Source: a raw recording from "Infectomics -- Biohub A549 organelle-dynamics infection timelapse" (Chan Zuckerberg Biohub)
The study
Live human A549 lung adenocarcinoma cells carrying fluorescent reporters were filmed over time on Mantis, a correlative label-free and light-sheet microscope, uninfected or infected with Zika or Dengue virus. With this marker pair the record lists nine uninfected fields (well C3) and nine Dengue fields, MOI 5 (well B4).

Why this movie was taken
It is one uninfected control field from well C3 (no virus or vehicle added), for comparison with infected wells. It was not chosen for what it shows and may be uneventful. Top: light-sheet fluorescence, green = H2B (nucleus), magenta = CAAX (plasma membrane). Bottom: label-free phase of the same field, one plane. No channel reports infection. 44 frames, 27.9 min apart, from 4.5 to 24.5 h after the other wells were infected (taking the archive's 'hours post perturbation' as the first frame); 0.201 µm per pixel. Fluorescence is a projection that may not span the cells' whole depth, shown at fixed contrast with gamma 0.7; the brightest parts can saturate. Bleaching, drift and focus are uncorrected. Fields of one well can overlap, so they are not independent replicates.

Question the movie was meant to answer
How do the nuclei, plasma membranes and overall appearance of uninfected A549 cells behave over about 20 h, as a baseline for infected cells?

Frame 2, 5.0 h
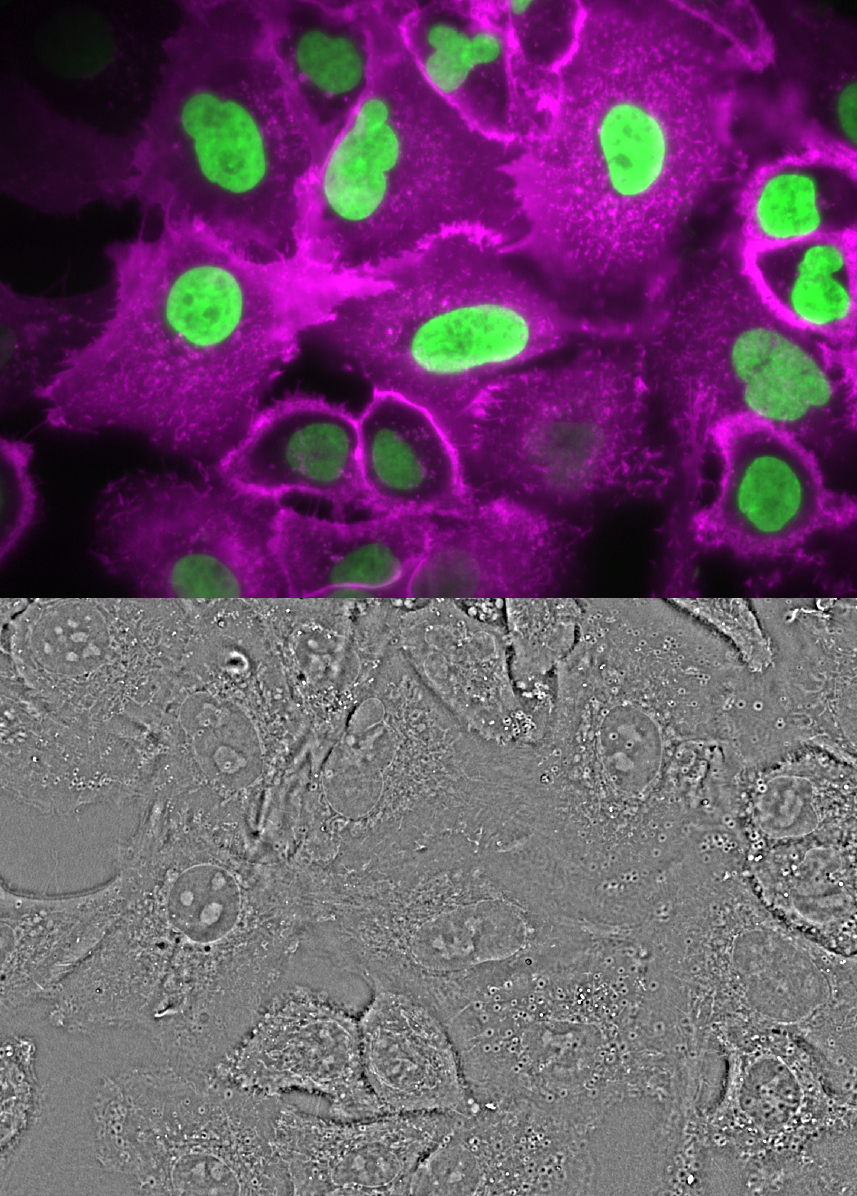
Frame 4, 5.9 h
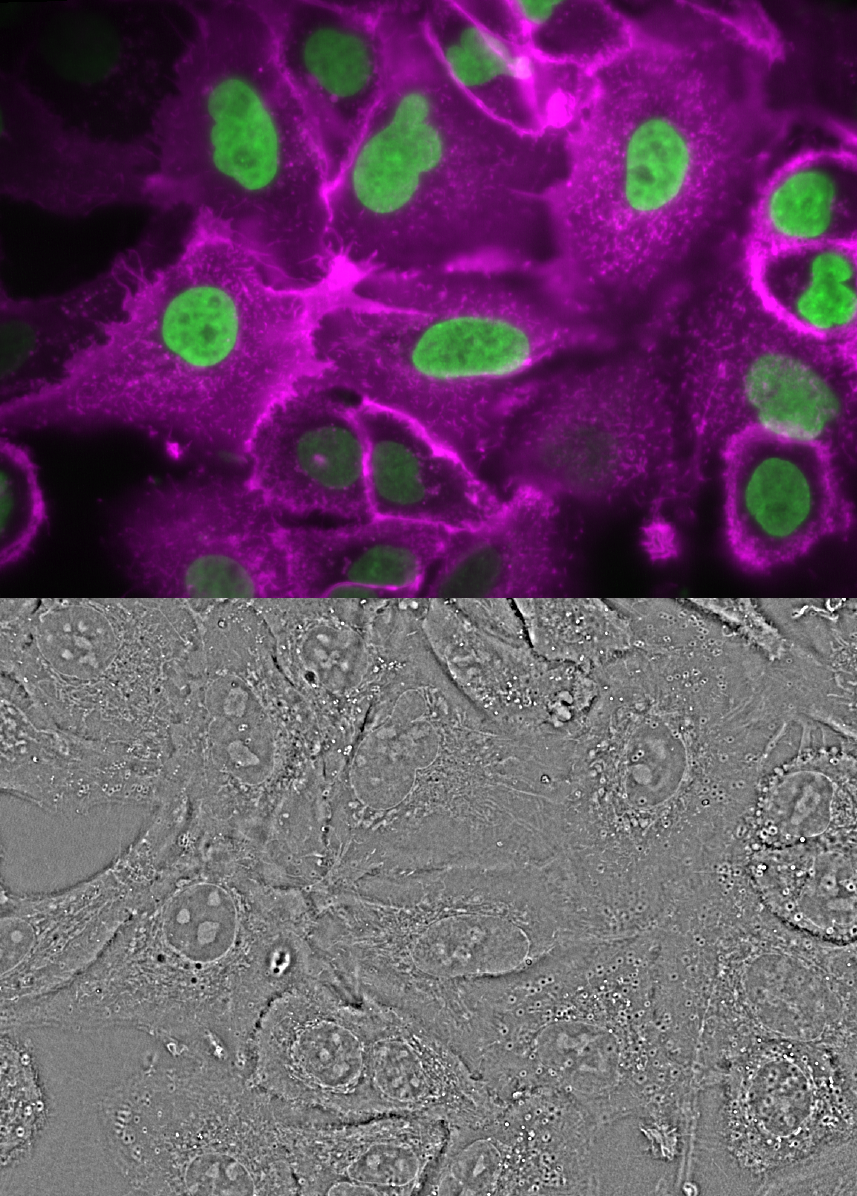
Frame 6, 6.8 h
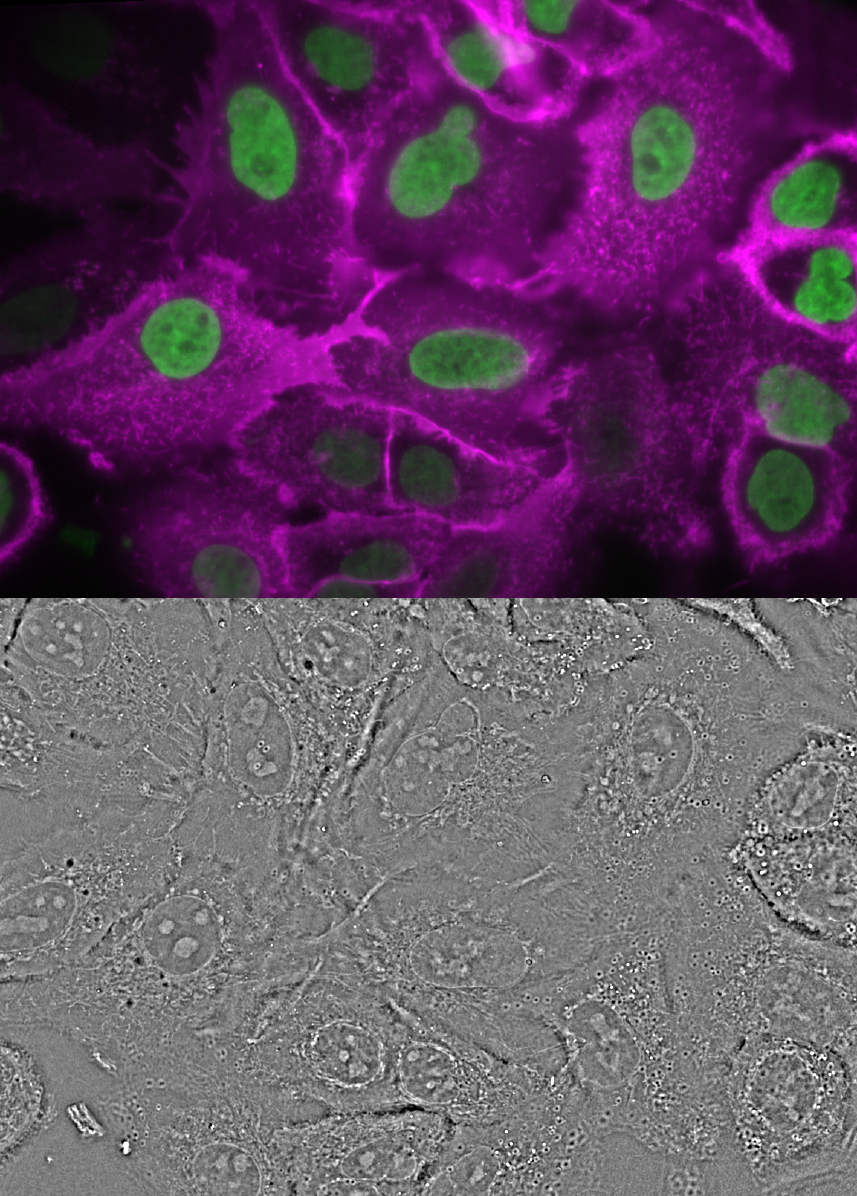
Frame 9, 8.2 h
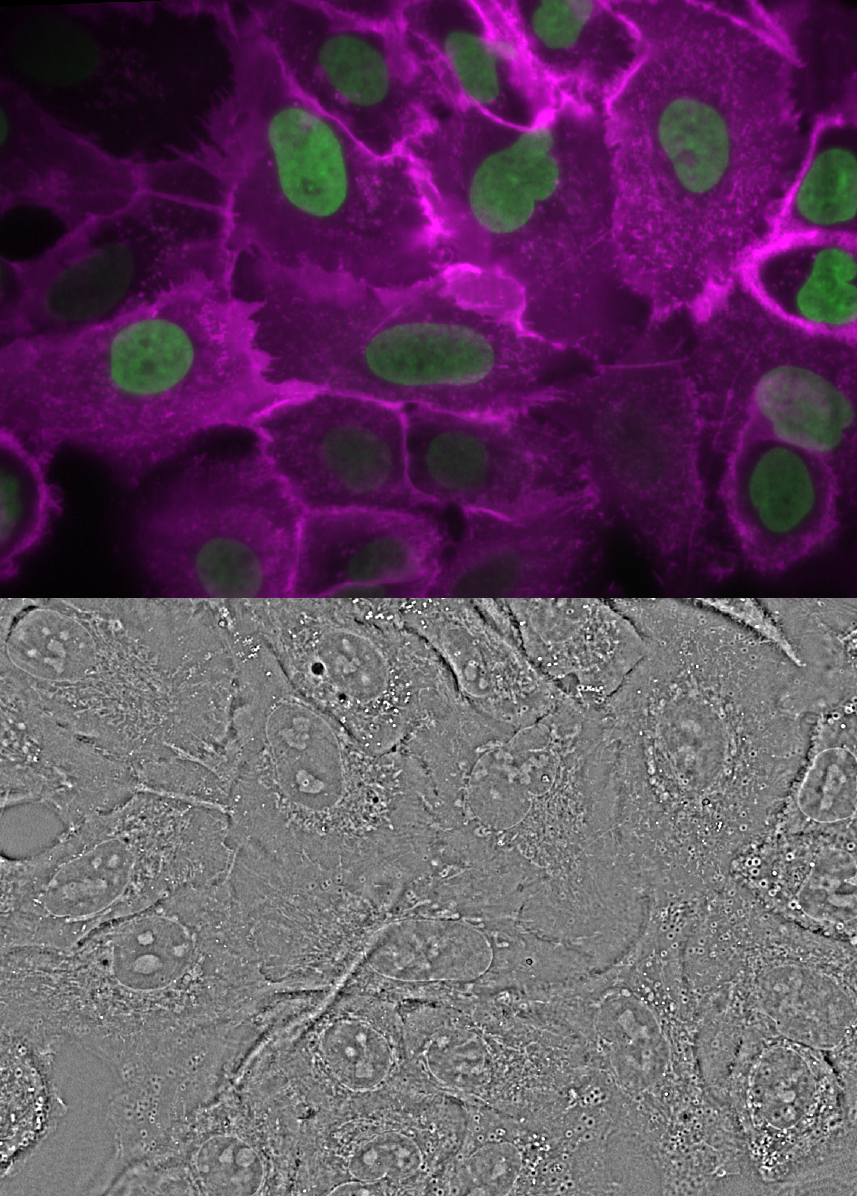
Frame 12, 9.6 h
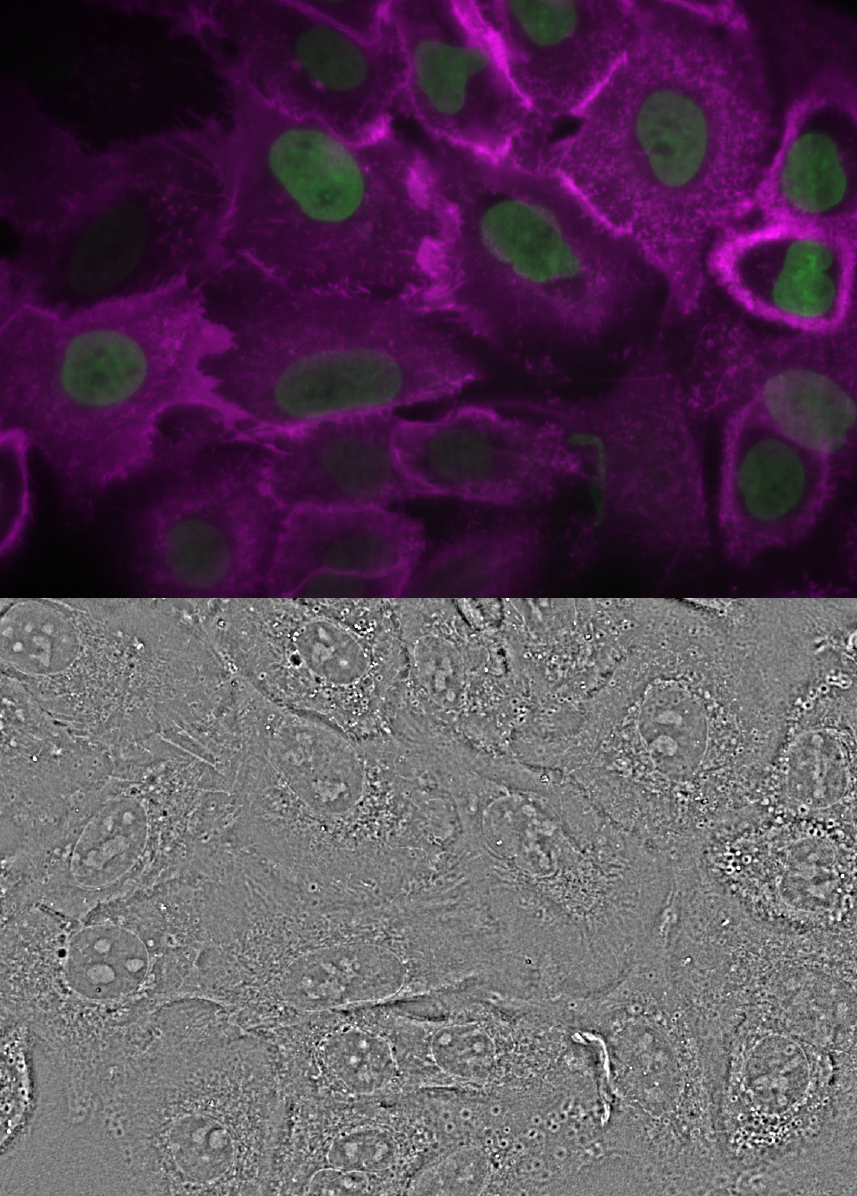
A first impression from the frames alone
No mitotic entry for about 12 h, then five divisions within about 5 h. The frames show one probable newly divided pair at 4.5 h, then no condensed chromosomes until 17.1 h. Then come the lower-left edge cell, the right-edge cell, the central oval-nucleus cell, the lower-right cell and the faint-H2B cell by 21.7 h. In an unsynchronised population with roughly daily divisions, events should be more evenly scattered. Inference: plating, medium change or illumination onset may have delayed the cells and released them together; chance and edge effects in one small field remain possible. If common to the well, this would confound any claim about virus effects on division timing.

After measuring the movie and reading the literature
Division gap in one field is probably chance
In one view of uninfected lung cancer cells no division was seen for about 12 hours and then four clear and one uncertain division came within about 4 hours, but 15 divisions in four other views of the same well fell in that gap, so chance is more likely than a well-wide pause.

Cells in an unsynchronised culture enter mitosis at scattered times, so a long silence and then a burst could mean that something delayed them. The first reader saw this in one uninfected A549 field and suspected plating, medium change or light. The decisive tests, a dark or low-light control and the remaining fields of the well, could not be run, so no cause is tested here.

The pattern is largely there. One telophase pair appears at 4.5 h; no condensed chromosomes follow until about 17 h; then four clear divisions and one uncertain edge cell occur by 21.2 h. One of them, the lower-right cell, had already rounded by 14.3 h with its nucleus intact. Fading does not explain the gap, because rounding shows in the unbleached phase image. A modest detector found 4 of the 5 listed events and, in the gap, only drifting debris above its threshold.

A well-wide pause is contradicted: 15 of 28 divisions in four other fields of the same well fell between 5 and 17 h, in 4 of 4 fields. Five came by 6.4 h and may have been committed before filming; ten did not. Over those four fields, divisions per 4 h were 6, 4, 4, 7 and 7, compatible with a constant rate (p = 0.78), although 28 events give little power. No overlap of 10% or more was found between fields, but all belong to one well.

Several measurements point the other way. Gap and cluster together have a chance probability of 0.005 in this field, and the longest gap 0.013, or about 0.06 after correcting for five fields. A second field gives 0.03. From 6.9 to 14.5 h, three of the five fields had no division. Two others had six, and the pooled stretch is not unusual (p = 0.115, or 0.46 without this field), so a partial slowdown is neither shown nor excluded.

Light is a possible cause of such a slowdown. H2B signal fell by 81-86% by frame 14 in each of the five other movies opened; the main movie also faded but its first frame is saturated, so no equal figure is given. Fields that kept dividing lost as much signal as those that did not. Strong light is known to disturb mitosis in other cells, the nearest paper opened being PMC10620154 (also).

The record has no paper. My judgement: a largely correct observation, most probably (about 70%) chance in a small field, counted by one unblinded observer. What remains is a caution: one field gives too few divisions to serve as a timing baseline.

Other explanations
1) Partial slowdown common to the well (light, medium change or plating), cells already committed dividing first: about 18%. For: 3 of 5 fields empty from 6.9 to 14.5 h; only 6 of 34 pooled events in the emptiest 7.5 h; published light effects on mitotic entry. Against: that scan gives p = 0.115 with the main field, 0.46 without; six divisions occurred in that window in two fields with similar signal loss. Cause untested. 2) Full well-wide arrest and release: about 1%; 15 divisions in 4 of 4 other fields contradict it. 3) Local cause in this field (lineage, density): about 8%, untested. The main-movie dividers are not neighbours; elsewhere neighbours do divide together (000000 frames 35-37, 001000 frames 23-24), which may be sister synchrony (inference) and makes chance clusters likelier than the tests assume. 4) Missed mitoses: about 3%; see tried_and_rejected.

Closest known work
Nearest: PMC10620154 (passages opened): RPE1 cells with H2B-mNG under strong 488 nm light; mitosis is prolonged, and its introduction cites earlier work that 488 nm light inhibits mitotic entry by dose. Same: repeated light on H2B cells. Differs: measures mitotic duration against low light; no gap-then-release. PMC12738901 PhotoFiTT (passages opened): CHO and HeLa; near-UV delays mitotic rounding from 0.6 J/cm2, blue and red only at 60 J/cm2. Differs: known doses and controls, absent here. PMC8718804 (passages opened): PC3 under blue light; mitotic duration was not a sensitive readout. PMC3180452 (not opened, abstract only): automated H2B timing of mitosis and interphase. Nothing new is left to claim from this movie beyond one field's division times.

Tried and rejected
Projection, display or excerpting: all 44 frames were viewed, none of the main movie is blank, and phase does not bleach, so rounding stays visible. The fluorescence projection may not span a rounded cell's depth and phase is one plane, so a brief division between frames 27.9 min apart or above the plane could be missed; newly split pairs would usually show in the next frame (inference). Cropping matters: the lower-left cell is at the edge and edge events in other fields are also less certain. Field 000000 has frame 2 blank and looked poorly focused at frames 1 and 13, so its count is if anything low. Overlap: shift-searched correlation, control (10% strip, one frame later) 0.75 membrane and 0.50 phase; field pairs at most 0.46 and 0.34, so no overlap of 10% or more was found; smaller strips are not excluded. An earlier overlap test was spoiled by fixed background and dropped. Dengue field: detector gave scattered candidates, precision too low to use; zoomed and Dengue views returned no pictures; one detector run ended without output. Manual list made by one unblinded observer. Left out of it: a possible left-edge event in 001000 at frame 42 and a pair in 001002 at frame 1 that may have divided just before filming. Event times are first visible frames, so they mix entry and completed division.

